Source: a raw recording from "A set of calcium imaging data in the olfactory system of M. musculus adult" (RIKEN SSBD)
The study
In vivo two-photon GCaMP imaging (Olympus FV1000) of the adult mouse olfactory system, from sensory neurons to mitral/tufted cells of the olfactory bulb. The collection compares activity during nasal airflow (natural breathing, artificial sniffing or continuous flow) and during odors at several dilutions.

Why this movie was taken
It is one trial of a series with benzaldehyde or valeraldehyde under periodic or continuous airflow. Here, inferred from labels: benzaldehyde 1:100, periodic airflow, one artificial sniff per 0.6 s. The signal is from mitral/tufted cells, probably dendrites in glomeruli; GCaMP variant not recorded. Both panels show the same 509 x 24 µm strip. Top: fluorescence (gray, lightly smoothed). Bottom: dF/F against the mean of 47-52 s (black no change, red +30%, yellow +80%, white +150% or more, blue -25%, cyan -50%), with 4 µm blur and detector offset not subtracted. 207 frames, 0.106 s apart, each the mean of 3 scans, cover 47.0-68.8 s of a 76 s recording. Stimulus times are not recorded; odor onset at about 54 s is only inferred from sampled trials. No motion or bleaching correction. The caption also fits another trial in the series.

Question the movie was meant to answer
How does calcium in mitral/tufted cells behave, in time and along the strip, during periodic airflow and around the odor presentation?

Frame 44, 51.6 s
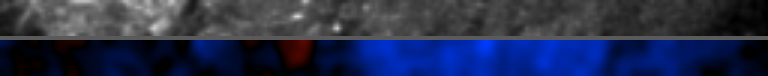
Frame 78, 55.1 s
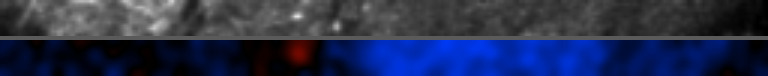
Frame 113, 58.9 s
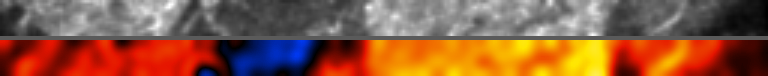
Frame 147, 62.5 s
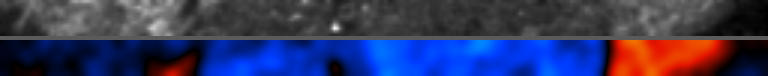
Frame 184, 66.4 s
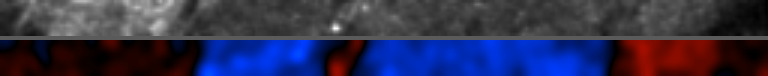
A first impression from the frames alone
Two adjacent presumed glomeruli move from near-synchrony to near-alternation during the probable odor. Seen: before odor the neuropil beyond peaks about 0.1 s after the middle-right tufts. During odor it peaks about 0.3 s after them, which is half a sniff. Sampled moments alternate: at 58.9 and 61.3 s the middle-right tufts are high while the neuropil beyond is relatively low, and at 58.1 s the reverse holds. The middle-right tufts keep their phase, so only one partner shifts. The notes report near-normal order by 62.6-63.2 s. Inference: airflow drive and odor drive may reach the same tufts with different latencies, or odor may recruit lateral inhibition that allows the neuropil beyond to fire only after its neighbour falls. Sniff phase is known to carry odor information, but a reversible slip of one tuft territory against a phase-stable neighbour deserves a proper measurement.

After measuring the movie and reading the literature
Benzaldehyde makes neighbouring glomerulus territories fire in alternation
In three of three benzaldehyde recordings of what looks like one mouse, one patch of olfactory-bulb output dendrites fired almost half a sniff after its neighbour, while in two of two valeraldehyde recordings the same patch responded more strongly with almost no delay; the cause of the slip was not tested.

What could not be tested comes first: the cause. There is no sensory-axon signal, no second dilution or sniff period and probably no second animal. The lag can be measured; why it appears cannot.

Each artificial sniff lifts calcium in neighbouring territories of mitral/tufted dendrites. The first reader noticed that during probable benzaldehyde the far territory (F) stops following its bright neighbour (MR) and nearly alternates with it. This is confirmed. Peak lag goes from 0.099±0.019 to 0.282±0.033 s in a 0.598 s cycle, growing across the odor from 0.21 to 0.31 s, and correlation reverses from +0.70 to -0.91. On a fixed clock MR stays within a few degrees while F moves about 120.

Counting cycles with a lag above 90 degrees, the two periodic benzaldehyde trials give 0 of 25 before odor and 18 of 18 during it. Benzaldehyde in continuous airflow gives 9 of 9 during odor, with no earlier rhythm to compare. Two valeraldehyde trials give 0 of 18 during odor, although F responds more strongly there, to about 4.5 times baseline. That is the best control: the same dendrites with more calcium show no delay. Deconvolution, stray-light subtraction and sub-regions leave the effect, and synthetic traces averaged like the movie return their true lags.

Results against the first reading: normal order does not reliably return. In the main movie it is approached for about a second, then a weak lag of 152-179 degrees persists; the replicate stays near synchrony. The middle-left region also shifts, possibly through stray light.

On mechanism, F shows an enlarged peak after the last MR peak in both periodic benzaldehyde trials but not in continuous airflow. That would fit release from inhibition, or self-limiting input as odor washes out. Against gating by MR, F starts only about 0.06 s later on the first odor sniff, and alternates equally well when MR hardly modulates. The continuous-airflow trial also makes a contest between airflow and odor drive unnecessary.

The record names no paper. The likely source, Iwata et al. 2017, is titled for phase coding of odor identity, seen only as a citation; from memory it reports odor-evoked phase shifts. The nearest paper opened, PMC7378796, reports odor-evoked timing shifts in single output cells. What remains is a well-controlled example from one pair and two odors: a new case of a known kind.

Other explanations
1. Slow GCaMP decay or saturation. For: F calcium is high. Against: the stronger valeraldehyde response has no added lag; maximum extra lag 23-44 deg against about 120; a synthetic trace with F decay 0.4 s against 0.15 s gains only 0.036 s. <3%.
2. Stray light, motion, scan averaging. Against: sharp border, uniform phase, little motion, absent with valeraldehyde, synthetic 3-scan averaging recovers known lags. <3%. Caveat: motion reached 4 display px in single Bz58 frames.
3. Lateral inhibition: F fires as MR falls. For: F has an enlarged peak after the last MR peak in 2 of 2 periodic benzaldehyde trials (3.14 against 2.57; 3.03 against 2.16). Against: no enlarged peak in Bz57 (2.77 against 2.78), so 2 of 3 overall; F starts only about 0.06 s after MR at the first odor sniff; with continuous airflow MR modulates little (0.19) yet F alternates equally well; under valeraldehyde MR also responds and F is not delayed. About 20%.
4. Late or self-limiting input to F itself (high-affinity receptor neurons or local inhibition blocking at peak concentration). For: prompt first response, growing lag, offset surge in 2 of 3. Against: no axon data; the lag hardly grows in Bz57 after its first cycle (160-171 deg). About 35%.
5. Slow benzaldehyde arrival at F's receptor zone. Against: near-simultaneous first onset. About 15%. The rest is mixtures.

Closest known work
Nearest opened: PMC7378796. Same: odor shifts sniff timing in some bulb output cells (putative mitral cells 269 to 207 ms) while putative tufted cells keep theirs. Differs: single cells, an advance and not a large delay, no neighbouring pair. Left as new relative to it: one glomerulus-sized territory delayed to near-alternation with a phase-stable neighbour by one of two odors.
Iwata et al. 2017 (no PMC id, not opened): title claims phase coding of odor identity; probably reports such shifts in these very data.
PMC8059884 (passages): input latency to mitral/tufted cells varies by glomerulus and odorant; little evidence of lateral or feedforward inhibition behind suppression. Glutamate imaging; no alternation in passages read.
PMC8578712 (passages): glomerular input latency under drugs; no odor-induced alternation there.
PMC6597857 (passages): inhalation timing across cell types; feedforward inhibition suggested for late responses.
PMC9145232 (passages): mitral/tufted cells follow pulsed odor; no neighbour alternation there.

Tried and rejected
Could not be run: sensory-axon imaging, other dilutions and sniff periods, raw 28 Hz timing, other animals. Came out against the first reader: stable return to normal order (fails in Bz59). Came out against lateral gating: Bz57 offset peak, first-sniff onset. Rejected as causes: stray light, unequal GCaMP decay, motion, saturation and duplicate frames, high calcium alone.
Averaging: the top panel is lightly smoothed and each frame averages 3 scans, 5.65 frames per sniff. A synthetic 28 Hz trace averaged the same way returns true lags of 0.03, 0.08 and 0.28 s as 0.030, 0.081 and 0.279 s at equal decay; with slow F decay the 0.28 s case wraps past half a cycle. The excerpt (47-68.8 of 76 s) covers baseline and odor but cuts late recovery. Odor times and airflow clock are inferred.
Ten searches did not return the probable source paper.

